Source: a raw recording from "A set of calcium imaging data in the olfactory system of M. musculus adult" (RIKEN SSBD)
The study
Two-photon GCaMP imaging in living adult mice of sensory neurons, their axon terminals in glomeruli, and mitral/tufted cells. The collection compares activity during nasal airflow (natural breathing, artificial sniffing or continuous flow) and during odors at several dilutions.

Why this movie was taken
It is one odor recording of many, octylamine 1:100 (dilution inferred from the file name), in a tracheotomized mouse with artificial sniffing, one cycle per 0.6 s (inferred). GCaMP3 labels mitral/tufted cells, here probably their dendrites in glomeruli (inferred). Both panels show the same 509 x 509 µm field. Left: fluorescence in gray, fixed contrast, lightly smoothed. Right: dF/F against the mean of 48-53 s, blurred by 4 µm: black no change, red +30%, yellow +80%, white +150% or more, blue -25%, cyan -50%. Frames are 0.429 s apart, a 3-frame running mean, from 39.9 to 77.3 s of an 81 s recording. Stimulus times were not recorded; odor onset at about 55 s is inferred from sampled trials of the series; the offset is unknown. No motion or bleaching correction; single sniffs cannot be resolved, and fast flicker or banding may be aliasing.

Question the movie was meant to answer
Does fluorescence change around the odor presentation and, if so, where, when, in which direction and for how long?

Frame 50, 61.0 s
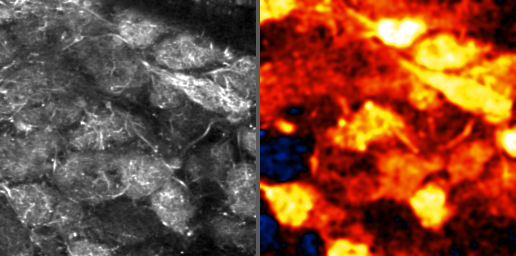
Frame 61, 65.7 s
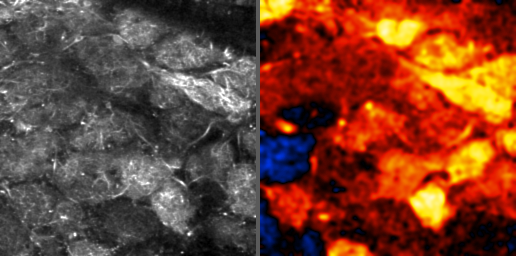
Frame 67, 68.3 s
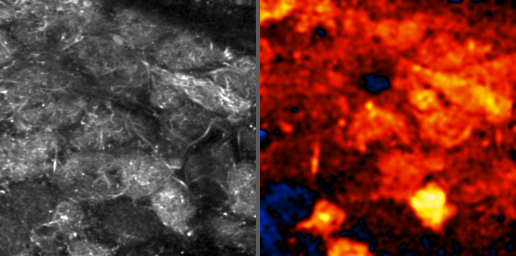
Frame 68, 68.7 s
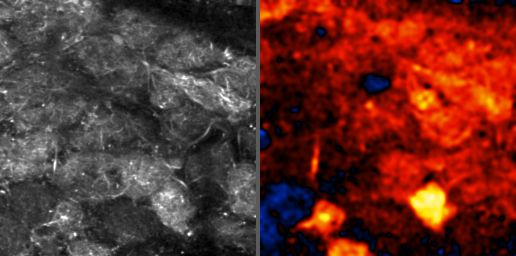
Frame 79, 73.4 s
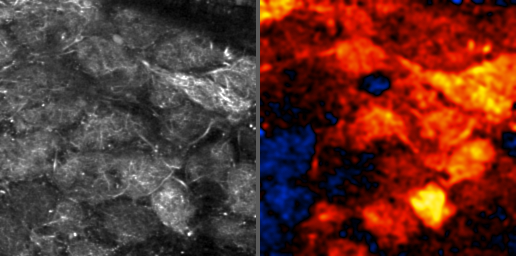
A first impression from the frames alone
A second off-response, in a glomerulus that also responds at onset. Seen: this tuft is strongly active near 56.7-58.0 s, fades through 65.7 s, then brightens again by 68.3-68.7 s while the fibrous tuft touching it is falling, and fades by 70.9 s. The rise forms a rosette around several small dark holes. The notes describe off-activity only on the other side of the field. Two separated off-responders with similar timing suggest a circuit event rather than one odd cell. Inference: release from inhibition supplied by, or shared with, the fibrous glomerulus, or post-inhibitory rebound. The holes could be unlabelled interneuron bodies or vessels.

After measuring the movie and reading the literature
Glomerulus brightens near odor end, one trial only
One small input station of the mouse smell center brightened when the odor came on and again at about the time the odor seems to have ended, but the second brightening appeared in only one of three repeats, so it is a real but unreliable example of a known response type.

What counts against the finding comes first. The second brightening occurs in 1 of 3 octylamine trials of this field. Odor timing is not recorded, and no mechanism test can be run on these files.

What is seen: in trial 7 the small round tuft rises with the odor to +131%, declines to about +60% at 66.5-67.0 s, climbs to +97% at 68.2 s and decays. The rise is about nine times the baseline variation of the same measure. It appears in absolute fluorescence at every ROI size while the bright neighbour falls. It survives subtraction of the surround and of a share of the neighbour's signal, and it remains in frames that share no raw data, so averaging did not make it. Shifts are at most 0.2 px and local structure is preserved. The rise is strongest in the lower half and spills into a strip that was already climbing. The rosette is present during the odor as well, and only stands out when the neighbour dims.

What is not supported: the circuit reading. In 2 of 2 other trials the tuft responds at onset but falls at the moment of the supposed off-response. Their later slow rise is mostly surround signal. The bottom-left off-responder is found in 3 of 3 trials by the same measurement, so the two sites dissociate. Release from the fibrous glomerulus predicts a rebound when that glomerulus is driven harder and falls further. In 2 of 2 such trials the tuft falls instead. Weakly negative step correlations in those two trials (-0.25, -0.39) are the only measurement leaning the other way, beyond the trial-7 timing itself. Post-inhibitory rebound is possible, but the tuft never goes below baseline. A coincident network event is also possible: rises of similar size occur mid-odor in 2.5% of overlapping discs. Trial 7 was already unusual at onset, but one trial cannot show that this mattered.

The source paper could not be located. Nearest in print is PMC8474650, with on-and-off responses in 28 of 500 mitral/tufted glomerular measurements and none like them in sensory input. OFF glomerular regions are in PMC3578271 and mitral-cell off-responses in PMC4219419. What is left as new is one glomerulus whose off-peak came in one trial of three. Claimed for this glomerulus only: a real local event near odor end; cause and mechanism untested. A test would be more repeats with recorded valve times, varied odor duration, and sensory-axon imaging of the same glomerulus.

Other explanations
Percentages for 1-4 are alternative or overlapping mechanisms, all untested directly. 
1) Release from inhibition by the fibrous glomerulus: about 7%. For: opposite-sign changes in trial 7, timing within about one frame, shared border; weakly negative step correlations in trials 8 and 9 (-0.25, -0.39). Against: in 2 of 2 other trials the fibrous tuft is more strongly driven (ROI peaks about +2.7 against +1.6) and its core falls by 0.98 and 0.81 F0 against 0.73, yet the tuft falls with it; plateau step correlation in trial 7 is 0.01. 
2) Post-inhibitory rebound: about 15%. For: decline during odor, then a peak. Against: the tuft is never below baseline (lowest +0.54 in the trial), so inhibition is unseen; the decline could be adaptation. 
3) One circuit event shared with the bottom-left off-responder: about 10%. For: same start frame in trial 7. Against: that site responds as much or more in trials 8 and 9 (3 of 3 overall) without the tuft peak. 
4) Sensory-axon or odor-delivery cause: about 20%, untestable here. A field-wide delivery or sniff change is disfavoured: whole-field signal falls, and rise maps outside this spot correlate 0.90-0.96 between trials. A receptor-specific change is not excluded. 
5) Spontaneous or slow network event coinciding with offset: about 30%. For: 1 of 3 trials, mid-odor rises of similar size elsewhere, and the strip below already climbing. Against: no baseline disc rises by more than 0.18 in this trial, and the start frame matches that of the other off-responder. 
6) Motion, focus, bleaching, bleed-through or averaging artefact: about 3%.

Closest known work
PMC8474650 (opened at matching passages), nearest: two-photon imaging of mitral/tufted glomerular output with single-trial traces; 28 of 500 glomerular measurements showed both an on and an off response, 2 of 500 an off response, described as not seen in sensory input. Same: cell class, compartment, response type. Differs: repeated odor pulses and other odors; the passages read do not report an off-peak lost across repeats. 
PMC3578271 (passages): OFF responses in 2% of 91 responding glomerular regions; offset dependence of OFF cells checked by varying pulse length. Differs: mostly juxtaglomerular neurons. 
PMC4219419 (passages): mitral cells occasionally show off-responses; none in almost 1000 external tufted cell-odor pairs. Differs: cell bodies. 
PMC3610170 (passages): in awake mice odor offset can give apparent responses through sniff bursts, with variable trials. Differs: artificial sniffing here (inferred). 
PMC8059884 (passages): glutamate input to M/T glomeruli includes biphasic (excited and suppressed) signals in 3.5% of pairs, so slow dynamics need not be local inhibition. 
PMC11908152, PMC5719977 (keyword only): no match for the offset or rebound terms. 
Left as new: only that the peak was present in 1 of 3 trials at one glomerulus.

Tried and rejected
Falling neighbours making the tuft look brighter: rejected, absolute fluorescence rises. Bleed-through and surround: rejected as the cause, the peak survives subtraction. Running mean: rejected, non-overlapping frames keep the peak. Drift or focus within this movie: rejected. New rosette: rejected, pattern present earlier. One circuit event: not supported, sites dissociate across trials. My own idea of a delayed off-response in trials 8 and 9: withdrawn, it is mostly surround. My statement in the first submission that rise maps correlated 0.88-0.96 outside the spot was for the whole field; outside it is 0.90-0.96. 
Not excluded: a slight depth or physiological difference between trials (vertical offsets 0.3-0.7 px; baseline fine-structure correlation with trial 7 of 0.82 and 0.86; correlation within trials 8 and 9 falls to 0.71-0.85 after odor) could contribute to the missing peak. The excerpt omits the first 40 s and last 4 s, so rare spontaneous events there are uncounted.

